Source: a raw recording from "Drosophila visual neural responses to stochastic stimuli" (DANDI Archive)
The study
The authors image neurons of the motion-detection circuit in the optic lobe of living fruit flies during visual stimulation. They alter ion channel expression in single cell types to ask how the timing of inputs to the direction-selective cells T4 (light edges) and T5 (dark edges) sets speed tuning.

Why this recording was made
It is one of several from Tm3 neurons, which excite T4, in flies with RNAi against the calcium channel cacophony in Tm3 or in controls. This female fly carries the RNAi. The single panel shows two-photon fluorescence (930 nm excitation) of Tm3 axons with GCaMP6f, brighter when calcium rises. The clip is an excerpt (raw frames 6879-7658 of 11577), 4 raw frames averaged per movie frame, about 0.31 s apart, for about 60 s. Times assume the stated 13 Hz rate; a conflicting 3 Hz header is taken as an error. Averaging can hide fast signals. The stimulus during the clip is not stored and the scale is not recorded. Frames appear already motion-corrected, so black margins or jumps may occur; bleaching is uncorrected. Uniform flicker or horizontal stripes are probably stray stimulus light. Contrast is fixed within this movie but set separately for each. The clip was not chosen for its content and may be uneventful.

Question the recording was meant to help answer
How does calcium in Tm3 axons behave over time during visual stimulation when cacophony is targeted by RNAi in these cells?

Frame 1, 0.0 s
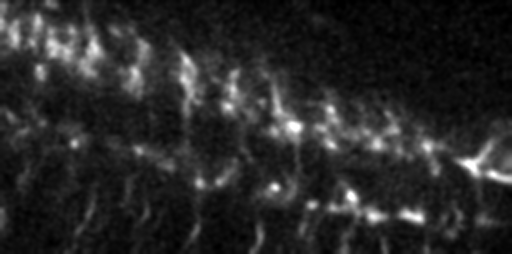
Tm3 neurons carry light-increment (ON) signals inward through the columns of the medulla. Other work shows that they receive strong input from L1 in layers M1 and M5, place their mainly presynaptic arbors in M8, M10, Lo1 and Lo4, and excite T4 dendrites in M10 (PMC5342825). T4 compares this input with differently timed partners such as Mi1, Mi4 and Mi9 to extract motion direction. Cacophony is the fly's Cav2-type channel and drives transmitter release at the fly neuromuscular junction. In Tm3, however, its removal left flash-evoked calcium unchanged in M1, M8 and M10, lowered it in the lobula arbors and cell body, and raised it in M5 (PMC5342825). What the knockdown does here therefore depends on which layer is imaged.

Here Tm3 processes form two strata, an array of clustered, column-like arbors and a second row of compact varicosities. Thin neurites bridge the two in a few columns and slender fibres continue beyond the second row. The frame alone does not assign layers.

GCaMP6f is brightest in scattered varicosities and dim in the connecting neurites. This could reflect higher calcium at release sites, but larger volume, more indicator or better focus would look the same. With a single frame, an unstored stimulus and no control, neither activity nor a knockdown effect can be judged yet.

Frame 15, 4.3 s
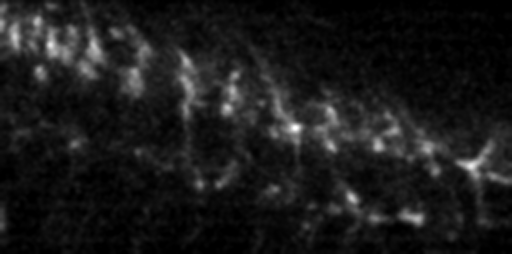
Calcium in the Tm3 axons is probably falling, as if a shared ON drive had just ended. The array stays bright until about 3.4-3.7 s apart from brief shared wavering (a dip at 0.6 s had reversed by 1.2 s), and then every compartment dims together. The loss differs by compartment: by 4.3 s the fibres beyond the second row have lost about two thirds of their signal and the second-row varicosities about half, whereas the column arbors of the first stratum have lost about a quarter.

A slip of the tissue through the focal plane could also favour one layer, but it should bring other processes into view as it removes these. None clearly does: the neurites descending from the central arbor and from the branched neurite at the array's edge stand out only because they dim more slowly than their neighbours. Faster clearance in thin fibres and small varicosities, and slower clearance in the large arbors, would give this order.

The interval therefore suggests that Tm3 axons carrying cacophony RNAi had held a raised calcium level, though a small focus change may be mixed in.

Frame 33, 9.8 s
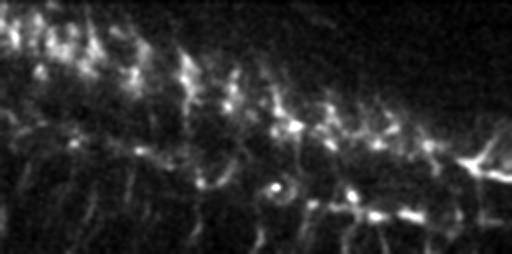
Calcium very probably rises together across the Tm3 axons, abruptly, after a quiet spell. The earlier decay ends in a low between about 5.5 and 7.7 s. Both strata, the edge neurite and the fibres beyond the second row then brighten within about 0.6 s, by 8.3 s, hold near that level, and step up again between 9.5 and 9.8 s. A common ON input depolarising many columns at once would do this.

The fibres do not lag: most of their signal is back at 8.3 s, when the first stratum has made about two thirds of its rise. All compartments share one sign, and the same varicosities and neurites are seen before and after, so calcium explains the change better than a new depth. The light in the tissue-free area also begins to flicker and rises with the second step, which fits stimulus light reaching the detector and suggests that a stimulus is now running.

If so, Tm3 axons still admit calcium despite cacophony RNAi, through residual Cacophony or other channels. Other work found that Tm3 responses in M8 and M10 persist without Cacophony (PMC5342825). Without stimulus timing or controls, the size and kinetics cannot be attributed to the knockdown.

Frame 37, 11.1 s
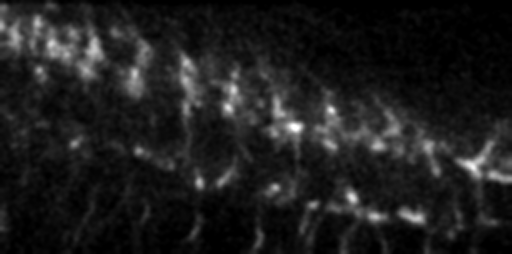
Calcium in the Tm3 axons probably slips back part of the way from the 9.8 s peak without leaving the raised state. By 11.1 s the first stratum has lost about a quarter of its signal and the second row about a third, with the encircled varicosity losing most; both remain far above the low that preceded the rise. The fibres beyond the second row fall furthest, to less than half at 10.8 s, then partly recover at 11.1 s.

The light in the tissue-free area drops over the same second. If that light leaks from the stimulus, the scene probably became darker, and an ON cell such as Tm3 would lose drive. Added stray light itself is too weak to account for the loss in the varicosities.

The neurites descending from central columns hold through 10.5 s while second-row varicosities dim. Slower calcium clearance in those processes would do this; slight refocusing remains possible. GCaMP6f itself usually decays within a few hundred milliseconds, so the gradual course suggests waning rather than ended drive. It does not reveal what cacophony loss contributes.

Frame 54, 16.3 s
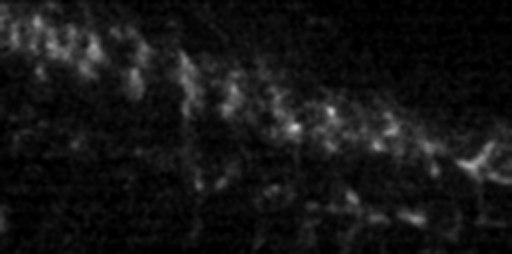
Tm3 axons recover full brightness and then lose it, so 8-13.5 s was one raised-calcium episode about five seconds long with a dip near 11 s. Both strata are back at peak by 11.7 s and stay high until 13.5 s. The fall then begins at 13.8 s and settles into a low by 15.4 s, broken only by a small shared blip at 15.7 s.

The fall has the same order as the one at 4 s. By 14.5 s the fibres beyond the second row have reached their resting level and the second row has lost about half of its signal. The column arbors and the descending neurites decline more slowly and are still settling at about 15 s. Withdrawal of a shared ON drive, with calcium clearing fastest in thin fibres and slowest in the larger arbors, explains both the synchrony and the order. The same arbors and varicosities remain in view as they dim, so defocus need not be the main cause.

The course of the fall is a property of these RNAi-carrying axons and their indicator; without a control it cannot be read as an effect of the knockdown.

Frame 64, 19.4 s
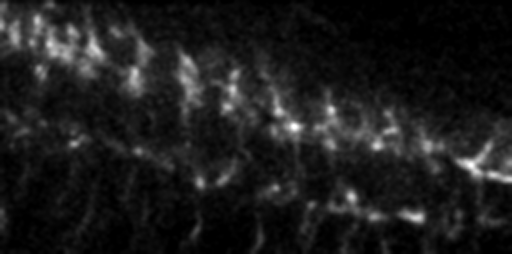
Calcium in the Tm3 axons rises again in a sharp, shared step. The low lasts until 18.2 s. By 18.5 s the first stratum has gained about a third and the second row about two thirds, and the outward process of the edge neurite has doubled. The signal then holds with slight growth to 19.4 s, still below the level reached in the previous episode.

A common ON input opening calcium channels across many columns fits a rise this fast in every compartment. The fibres beyond the second row hardly change before the step and rise with it, so they give no sign that the tissue refocused first. They become easier to trace by 19.4 s, as do thin links between second-row varicosities, as expected when the indicator in these same processes brightens.

The thick edge neurite takes part, so the change is not confined to release sites. It shows that Tm3 can be driven again after a rest of about four seconds despite cacophony RNAi, but not how strongly compared with a normal fly.

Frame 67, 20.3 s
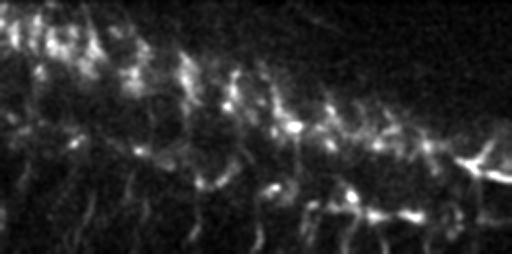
Calcium probably surges across the Tm3 axons on top of the raised state already under way. The first stratum dips at 19.7 s, the second row starts up by 20.0 s, and most of the gain comes by 20.3 s. The second row gains about two thirds over its level at 19.7 s and the first stratum more than 40 per cent, including the brightest central varicosity and the neighbouring arbors toward the edge neurite. Fibres beyond the second row about double, so the surge is shared but stronger in the second row and fibres, the same compartments that change most at the onsets.

The tissue-free area brightens in the same frames. Its extra light is much smaller than the gain in the varicosities, so it cannot account for them, but if it comes from the stimulus it marks a momentarily brighter scene. An ON neuron should respond to that with calcium entry.

The time between frames is too long to separate the light from the response. The surge shows that these terminals still follow a brief drive despite cacophony RNAi; the amount lost cannot be judged.

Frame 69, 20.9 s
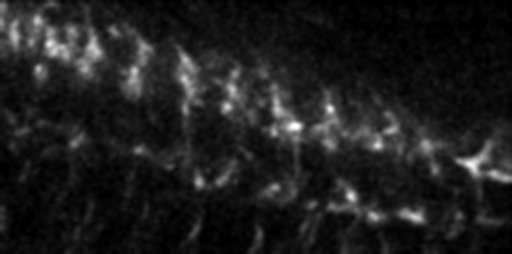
Calcium in the Tm3 axons probably falls back from the 20.3 s surge over about 0.6 s. The second row drops first and furthest: the encircled varicosity loses about 30 per cent by 20.6 s and over 40 per cent by 20.9 s. The first stratum loses about a tenth and then a fifth. The fibres beyond the second row lose over 40 per cent in the first step and then stop falling. The edge neurite dims in two similar steps, its outward process mainly in the first.

Light in the tissue-free area collapses at 20.6 s, consistent with a darker moment in the stimulus, which would withdraw ON drive. The descending neurites fall less than the varicosities, as they also did in the earlier declines, so the pattern follows the compartments rather than a fresh focal plane.

The quick fall also shows that the slow clearance elsewhere is not simply the limit of GCaMP6f in the second row and fibres. It remains a shared change in every compartment, and so supports reading the surge as calcium, though it says nothing firm about cacophony loss.

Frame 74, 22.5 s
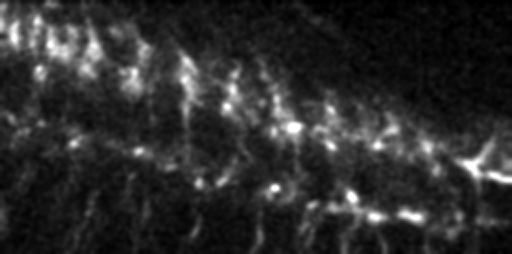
Tm3 axons stay in the raised-calcium state and their shared signal swings within it. Both strata, the edge neurite and the fibres beyond the second row rise to 21.5 s, drop at 21.8 s and climb again to 22.5 s, close to the height of the 20.3 s surge. The swing is larger in the second row and the fibres than in the first stratum, and the encircled varicosity nearly doubles between 20.9 and 22.5 s.

Every compartment moves in the same direction, in the proportions seen at the main onset, which is what fluctuating ON drive would produce. Rhythmic motion through the focal plane should instead bring some processes up as others go down, and no such exchange dominates here, although individual thin links do vary from frame to frame. Light in the tissue-free area also swings over this interval.

With the peak at 20.3 s this makes three maxima about a second apart. Three cannot establish a rhythm; a stimulus whose brightness varies irregularly would do as well. The swings show that the RNAi-carrying axons keep following their input, without giving a measure of cacophony loss.

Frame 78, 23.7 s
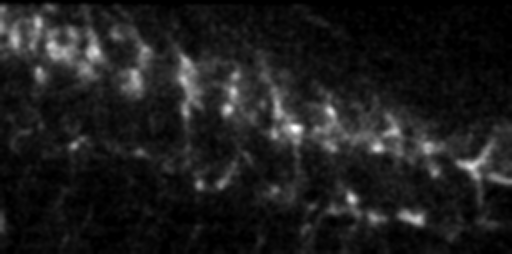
Calcium in the Tm3 axons falls again as the raised state that began near 18.5 s ends. The signal only wavers to 23.1 s. Then, by 23.7 s, the fibres beyond the second row have fallen almost to rest, the second row has lost over 40 per cent and the first stratum about a quarter. The encircled varicosity loses its bright core.

This repeats the falls at about 4 and 14 s in order and speed, and the raised state again lasted about five seconds. Waning ON drive followed by clearance at compartment-specific rates explains it. In the edge neurite the outward process loses half its signal while the descending process loses about a fifth; both decline, so the latter looks more distinct only by contrast. The open, ring-like arrangement of some first-stratum arbors far from the edge was already present in earlier bright frames and does not mark a change of depth.

Three similar falls roughly ten seconds apart suggest a repeating stimulus. Neither the fall nor its speed can be attributed to cacophony loss without a control.

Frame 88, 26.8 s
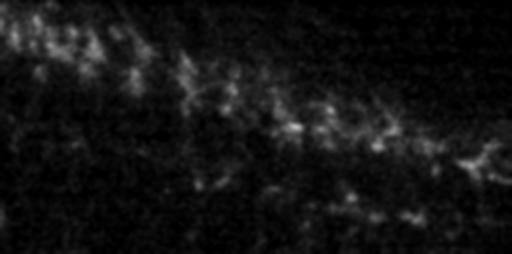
Calcium in the Tm3 axons clears to a resting level, with no new response. Second-row varicosities reach most of their fall by 24.3 s, whereas the first-stratum arbors, the edge neurite and the descending processes keep sinking slowly through about 25.5 s and drift a little lower to 26.8 s. That tail fits slow calcium clearance from the larger arbors after ON drive has stopped.

A brief positional wobble interrupts this at 26.8 s. A thin arched process appears between two neighbouring first-stratum columns and the processes descending from the central varicosity and the edge neurite are very faint. The tissue is displaced slightly along the array in that frame, and the varicosities themselves barely change, so this is a small movement and not an event in the cells.

The low matches the levels reached near 7 and 17 s in both strata, so bleaching is not measurable so far. It is probably a usable resting level for this fly, although without a control it cannot show whether cacophony RNAi alters resting calcium.

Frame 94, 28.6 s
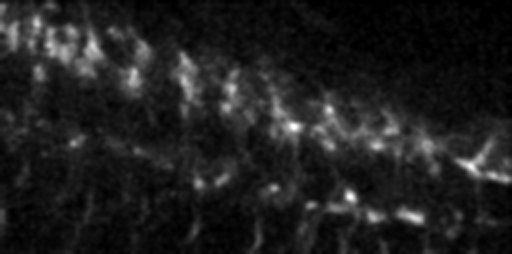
Calcium in the Tm3 axons rises together once more. The low persists through 28.0 s. The second row and the fibres beyond it begin to rise at 28.3 s, while the first stratum has made less than a tenth of its climb. By 28.6 s every compartment is clearly brighter, the second row at more than twice its resting level and the fibres at about three times theirs. The arched process seen at 26.8 s is gone by 27.1 s.

A shared ON input opening calcium channels across the columns fits the abruptness. The lead of the fibres and second row is real but short, about one frame, and they are also the compartments that empty fastest. Small, thin processes fill and clear quickly, and larger arbors follow more slowly. The fibres do not return earlier in the low, so refocusing before the rise is not needed.

Shared rises have now begun near 8, 18.5 and 28.3 s. Stimulus epochs repeating every ten seconds, each driving about five seconds of calcium entry, are the likeliest cause. How much cacophony RNAi changes that entry still cannot be read.

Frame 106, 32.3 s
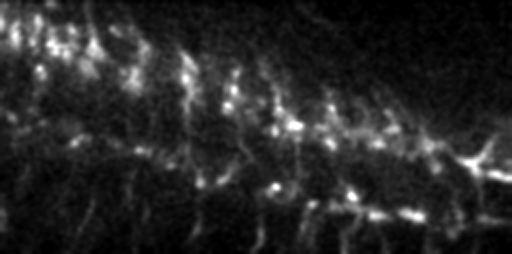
Tm3 axons remain in the raised-calcium state begun at 28.6 s, and their shared signal waxes and wanes without decaying. Both strata dip slightly at 29.2 s, peak around 29.5-30.5 s, sink through 31.7 s, then rebound within one frame by 32.0 s and stay high at 32.3 s.

The rebound is good evidence for calcium. From 31.7 to 32.0 s the second row gains about half and the first stratum about a fifth; fibres beyond the second row more than double. These are the proportions of the main onsets. Nothing dims in exchange, and the descending neurites, already visible at 31.7 s, hardly change, so a depth shift is not required. Renewed ON drive could open channels in many columns at once and produce so quick a rise. Light in the tissue-free area dips at 31.7 s and recovers with it, as if the scene had briefly darkened.

Tm3 can therefore probably be re-excited within a fraction of a second during an epoch despite cacophony RNAi. Without controls or stimulus timing, the knockdown's effect on amplitude or kinetics stays unknown.

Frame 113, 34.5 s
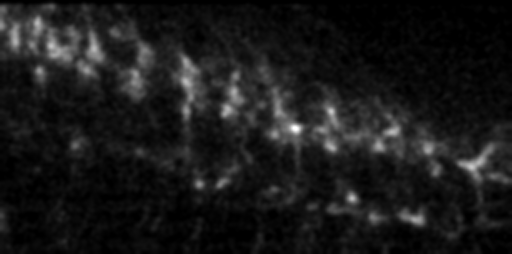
The raised-calcium state that began at 28.6 s ends, and the Tm3 axons lose signal in the same compartment order as before. A dip at 32.9 s recovers by 33.2 s. The fibres beyond the second row weaken by 33.8 s, the second row follows through 34.2 and 34.5 s with the encircled varicosity losing its bright core, and the first stratum declines last and least.

Withdrawn ON drive with calcium clearing fastest from thin fibres and small varicosities explains the order. The neurite beneath the brightest central varicosity keeps its brightness through 33.8 s and then dims slowly. At the array's edge the thick outward process loses about half its signal between 33.8 and 34.5 s, while the descending process loses less than a fifth. All of these fall or hold; none gains, as a new focal plane would require.

Similar falls came near 4, 14 and 23.5 s, about ten seconds apart. That regularity makes a repeating stimulus the likeliest pacemaker, with fly movement accompanying it a weaker alternative. Cacophony's role remains unreadable without a control.

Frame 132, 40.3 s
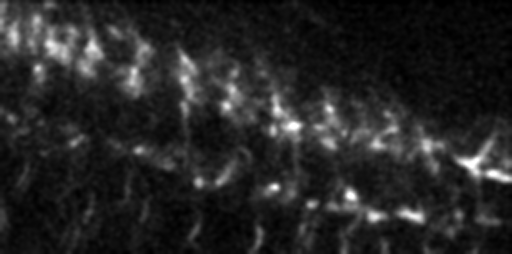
Calcium in the Tm3 axons clears to rest and then rises in a further shared response. Both strata and the edge neurite fade to a low at about 37.8-38.2 s. They brighten from 38.5 s, reach more than half their full range by 38.8 s, and climb more slowly to 40.3 s. A common ON input opening calcium channels across columns fits the step, and continued drive fits the climb.

Compartments again differ. The fibres beyond the second row have made most of their rise by 38.5 s, when both strata have made only about a quarter of theirs, so thin processes respond fastest. In the edge neurite the outward process grows by about 40 per cent between 39.4 and 40.3 s while its descending process stays level. The descending process has been the slower of the two in each fall, so a difference in calcium handling or in volume is a simpler account than a change of depth.

This onset, near 38.5 s, continues the ten-second series and makes a repeated stimulus epoch the likeliest pacemaker. The effect of cacophony RNAi on the response remains unmeasured.

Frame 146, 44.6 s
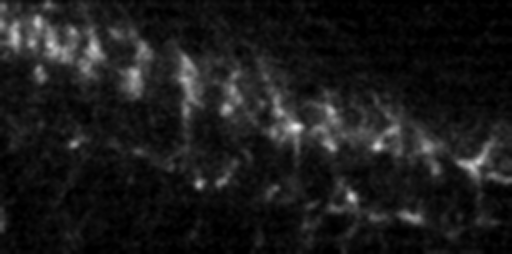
The Tm3 axons hold raised calcium, with one brief shared dip at 41.5 s, until about 43.7 s, and lose it over the next second. During the dip the fibres beyond the second row fall by almost half and the first stratum by about a tenth, and both recover by the next frame; a momentary loss of ON drive would do this. In the final fall most fibres have reached rest and the second row has lost about half of its signal by 44.6 s, whereas many first-stratum arbors persist.

Ended ON drive lets calcium clear at rates set by each compartment. The edge neurite's outward process fades most, its descending process stays traceable because it clears slowly, and fine oblique neurites along the outer side of the first stratum stand out only as their surroundings dim.

This fall extends the series near 4, 14, 23.5 and 34 s. Horizontal striping in the tissue-free area becomes stronger as the fall begins. It may be stray stimulus light changing as an epoch ends, which would tie the timing to the stimulus. Cacophony's contribution is still not revealed.

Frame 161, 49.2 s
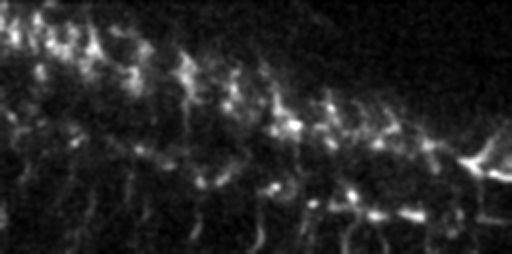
Calcium in the Tm3 axons settles to rest and then rises together for another response, from 48.6 to 49.2 s. Both strata and the edge neurite reach their low by about 46.2-46.8 s and stay there to 48.3 s, at the same level as the earlier lows. By 49.2 s the second row has almost tripled and the first stratum has nearly doubled.

Shared ON drive opening calcium channels across columns gives so abrupt a rise. The order is again informative: at 48.6 s the fibres beyond the second row have made more than half their rise, the strata less than a fifth. Some fibres are faintly visible at 47.7 s, too weakly to separate from frame-to-frame variation. Thin processes filling first agrees with their faster clearance. The tissue-free area also brightens by 49.2 s, but by far less than the varicosities, as if stimulus light had come on.

The onset near 48.6 s keeps the ten-second spacing. Each response has been of nearly the same size, so the RNAi-carrying axons neither fatigue nor bleach measurably. Whether cacophony loss makes them smaller or slower than normal remains unresolved.

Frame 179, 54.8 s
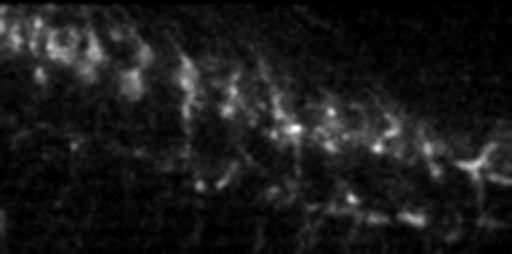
The Tm3 axons hold raised calcium for about five seconds and then lose it between 53.8 and 54.8 s, again faster in the second row than in the first. Until then both strata only waver, highest near 52 s, and the fibres beyond the second row weaken somewhat from about 52.3 s.

In the final second the encircled varicosity and its small neighbour toward the edge dim strongly, the next varicosities along the row persist longer, and the brightest central first-stratum varicosity loses about a quarter. Withdrawn ON drive, with calcium clearing at compartment-specific rates, accounts for this. The edge neurite's outward process falls by over 40 per cent; its descending process falls by less than a fifth, so it looks more prominent without having gained signal. A ring-like arbor far from the edge is easy to see now, but it has been there in other bright frames.

This fall keeps the ten-second series. Striping in the tissue-free area, stronger from 53.8 s as it was in the fall near 44 s, supports a stimulus-linked pacemaker. The contribution of cacophony loss remains unreadable.

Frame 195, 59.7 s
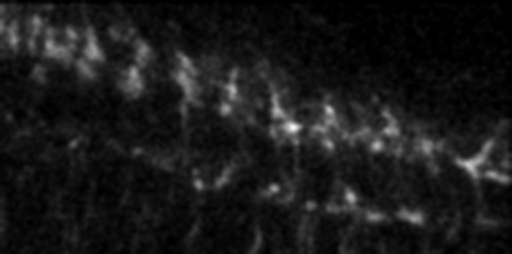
Calcium in the Tm3 axons clears to rest and begins to rise in a sixth shared response. Both strata and the edge neurite fade to about 57.2 s and stay near rest through 58.5 s. They then brighten together in one step by 58.8 s, to roughly half of a full response. Calcium entry after a common ON input fits the step: varicosities in both strata, the edge neurite and the fibres beyond the second row all rise in place, and the neurite beneath the brightest central varicosity rises too.

The signal wavers after that. By 59.4-59.7 s the first stratum has slipped back by about 15 per cent, while the encircled varicosity and the fibres recover after a dip. Earlier responses, such as those at 18.5 and 38.5 s, also paused at a partial level for a second or two before reaching their full height, so this response is probably incomplete and not weaker.

With onsets near 8, 18.5, 28.5, 38.5, 48.6 and 58.8 s, a regular pacemaker is well supported, almost certainly the repeating stimulus. Tm3 axons therefore probably respond to it with calcium despite cacophony RNAi, but this clip cannot give the difference from a normal fly.

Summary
Tm3 neurons relay ON signals through the medulla and excite T4. Here GCaMP6f marked two Tm3 strata, column-like arbors and a second row of varicosities, with neurites between them and fibres running onward (0.0 s). The array stayed in place for about 60 s while its signal alternated between bright and dim states, each about five seconds long. Rises began near 8, 18.5, 28.5, 38.5, 48.6 and 58.8 s; falls came near 4, 14, 23.5, 34, 44 and 54 s. From dim to bright, the first stratum rose about 1.8-fold and the second row and fibres about 2.8-fold. Falls were fastest in the fibres (about 0.3 s), slower in the second row (about 0.7 s) and slowest in the first stratum (about 1.3 s). Calcium driven by a repeating stimulus is the best explanation: every compartment rose and fell together, the same structures were seen in both states, and stray light in the tissue-free area flickered more while the axons were bright. Slight tissue movement occurred (26.8 s) but was small. Responses and resting levels did not decline, so bleaching was not measurable; the dimmer array at 59.7 s was probably a response still building.

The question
This movie answers the descriptive part of the question well and the causal part not at all. Tm3 axons carrying cacophony RNAi showed large, repeatable calcium signals about every ten seconds, sustained for about five seconds, with faster swings inside each (19.7-22.5 and 31.7-32.3 s). Two other knockdown flies alternated in the same way, with a two- to threefold rise, and one of three controls also repeated at about ten seconds. Another control gave sharp transients and the third an irregular signal. Planes, brightness and possibly stimuli differed between flies, so no knockdown effect can be drawn from them. Persistence of calcium is not surprising: complete loss of Cacophony in Tm3 left flash responses in M8 and M10 unchanged, reduced them in the lobula and enlarged them in M5 (PMC5342825). An effect on amplitude or kinetics needs stimulus times, matched controls, layer identity, a calcium-independent reference and proof of channel loss.

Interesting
1. Calcium signals differed by compartment. The second row and fibres changed most and fastest, and fibres led some rises by about a frame (38.5, 48.6 s), while first-stratum arbors cleared slowly. Surface-to-volume ratio, buffering or different channels could cause this. I am confident of the pattern in this fly; the two other knockdown flies shared the larger second-row change but not clearly the slower first stratum. Faster imaging with a co-expressed red reference, in knockdown and control layers, would test it.

2. Some first-stratum arbors far from the edge neurite look like open rings, in bright frames from early (3.4 s) to late (54.8 s). Tm3 processes may surround a column core occupied by other neurites. Confidence is low to moderate, since an oblique section could look similar. Sparse Tm3 labelling with column markers, or connectome comparison, would test it.

3. The edge neurite is unusually bright and thick. Its outward process follows each response quickly (half-fall about 0.45 s), its descending process slowly (about 1 s). It may be a main Tm3 neurite, an unusual Tm3 cell or another cell in the driver pattern. Its identity is uncertain; the two processes might even belong to different cells. Single-cell labelling and three-dimensional tracing would resolve it.

